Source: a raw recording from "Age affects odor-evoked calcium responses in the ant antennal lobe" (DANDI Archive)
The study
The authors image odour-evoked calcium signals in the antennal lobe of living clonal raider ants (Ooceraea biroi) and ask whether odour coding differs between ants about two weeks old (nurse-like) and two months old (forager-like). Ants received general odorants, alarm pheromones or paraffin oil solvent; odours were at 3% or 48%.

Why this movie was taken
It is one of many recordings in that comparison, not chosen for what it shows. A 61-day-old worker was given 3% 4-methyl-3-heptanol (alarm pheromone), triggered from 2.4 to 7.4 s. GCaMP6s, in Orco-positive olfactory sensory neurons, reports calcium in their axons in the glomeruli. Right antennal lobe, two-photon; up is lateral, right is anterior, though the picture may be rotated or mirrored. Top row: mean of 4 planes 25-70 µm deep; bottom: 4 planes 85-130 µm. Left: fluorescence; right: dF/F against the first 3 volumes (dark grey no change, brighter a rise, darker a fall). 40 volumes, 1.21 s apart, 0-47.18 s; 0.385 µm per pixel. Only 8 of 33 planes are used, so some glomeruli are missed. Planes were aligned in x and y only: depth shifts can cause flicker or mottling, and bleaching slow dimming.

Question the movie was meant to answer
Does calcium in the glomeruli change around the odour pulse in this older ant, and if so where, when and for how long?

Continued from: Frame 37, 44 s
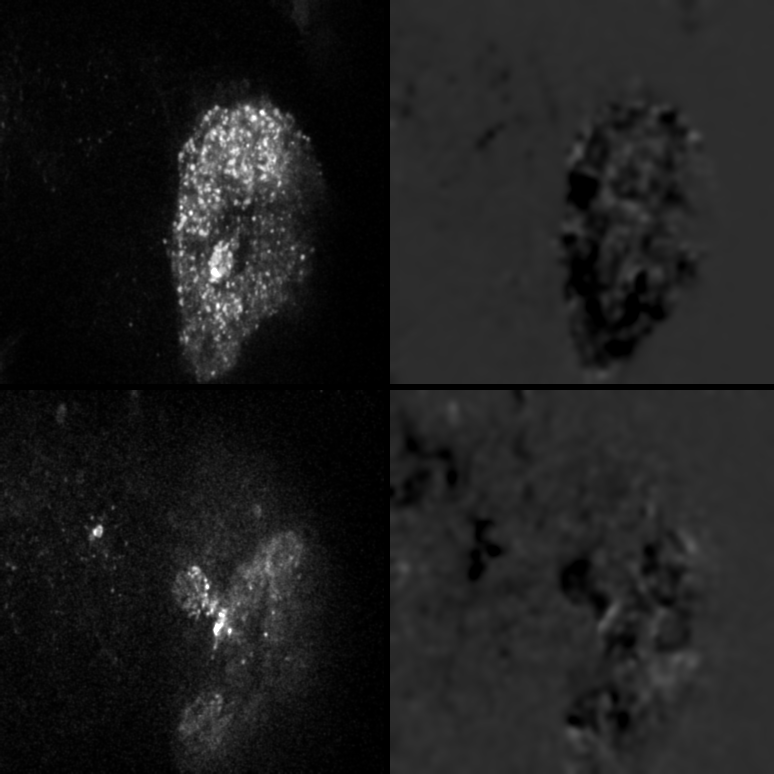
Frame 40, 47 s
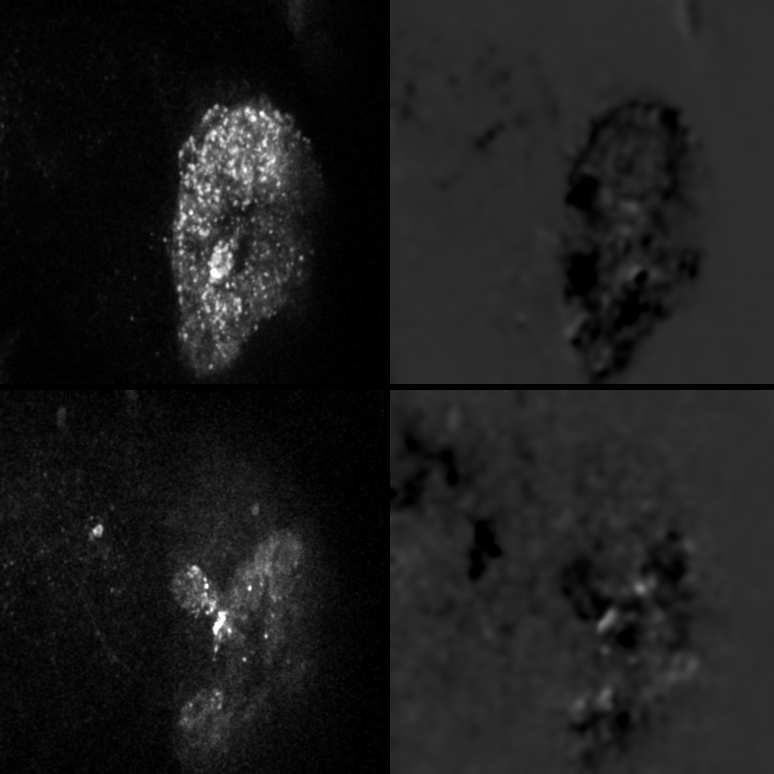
The sensory terminals end the recording, nearly 40 s after the pulse, without an odour response, and the lobe has not settled. In the shallow neuropil, the medial loss eases at 45 s, deepens at 46 s and eases again by 47 s. The lateral interior then looks even inside a thin dark border, which fits a slight shift of the tissue edge, but it lies about 11% below baseline and the whole shallow lobe about 14% below. Part of that loss arrives in a single volume at 46 s, so displacement probably adds to slow bleaching. Two posterior-border patches stay about a third or more below baseline; lasting displacement is likelier than sustained inhibition, though calcium loss cannot be excluded.

Deeper, the cluster beside the bright puncta lightens by 47 s, weakening the reduced-calcium reading, while the elongated cluster's lateral end darkens from 45 s.

Overall, no sampled glomerulus shows a clear, sustained calcium rise tied to the pulse. The rounded deep glomerulus at that lateral end came closest, but it rose as much later without odour. A brief or weak response could be hidden by movement, or lie in unsampled planes, so this does not show that the older ant failed to detect the pheromone.

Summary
In the ant's antennal lobe, Orco-positive sensory axons converge on glomeruli according to the odorant receptor they use. Odour-driven spikes bring calcium into their terminals, where GCaMP6s reports it and transmitter release passes the message to unlabelled downstream neurons. From 0 to 2.4 s the terminals were at rest; one compact shallow glomerulus was already bright and stayed so. During the pulse (2.4-7.4 s), a narrow shallow streak appeared near it and a rounded deep glomerulus, at the lateral end of the elongated anterior cluster, rose by about 5-8%, but the lobe's medial tip moved simultaneously. By 8 s only a small ring remained of the streak; ring and deep rise were nearly gone by 12 s. The ring returned at 17-18 s, the streak at 22, 24 and weakly 36-38 s, and the deep rise at 17-22 and 31 s, all without odour. Deeper terminals darkened and recovered in abrupt steps, notably at 21-23 and 31-33 s, and the shallow pattern of 12 s reappeared almost exactly at 35 s. The lobe probably rocked and tilted until the end, with some bleaching; shallow signal ended about 14% down.

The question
The movie answers only partly. No sampled glomerulus showed a clear, sustained calcium rise tied to the pulse. The best candidate is the rounded deep glomerulus, raised from about 4 s to 11 s and almost back to baseline by 12 s. Its onset would suit a response, but the rise was uneven, outlasted the pulse, ended as the tissue moved back, and was matched or exceeded at 19 and 31 s with no odour. The shallow streak was strongest at 5 s, yet returned on the same terminals at 24 s at about two-thirds of that strength. Displacement therefore explains both more simply, although a weak or brief response could be hidden. A second recording of the same ant and odour also moved and showed no clearer rise in what appears to be the same deep glomerulus. With many depths unsampled and a low dose, the ant may still have detected the pheromone. Age effects cannot be judged from one animal.

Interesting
The compact shallow glomerulus stayed much brighter than its neighbours from 0 to 47 s, at about 2.7 times the lobe average. A similarly bright patch lies in about the same place in two of three other ants examined, so it is probably a consistent feature of the lobe. Its axons may be denser, express more indicator or hold higher resting calcium. The brightness is certain, its cause is not. Co-expressing a calcium-insensitive fluorophore, or staining GCaMP and counting axons, would separate these.

A small labelled structure with fine processes lies well posterior to the deep glomeruli and dims from about 17 s, with a partial recovery at 36-38 s. It could be a stray sensory axon arbor or another cell type expressing the indicator; I am unsure which. Orco antibody staining and tracing, with antennal nerve cuts to see whether it degenerates, would test this.

Two patches at the shallow neuropil's posterior border begin to dim during the pulse and lie about a third or more below baseline late, while nearby tissue fluctuates. Lasting displacement is likelier than inhibition of sensory terminals, but I hold this weakly. Repeated odour and solvent trials with full-volume, depth-corrected imaging, then GABA receptor blockers, could distinguish them.

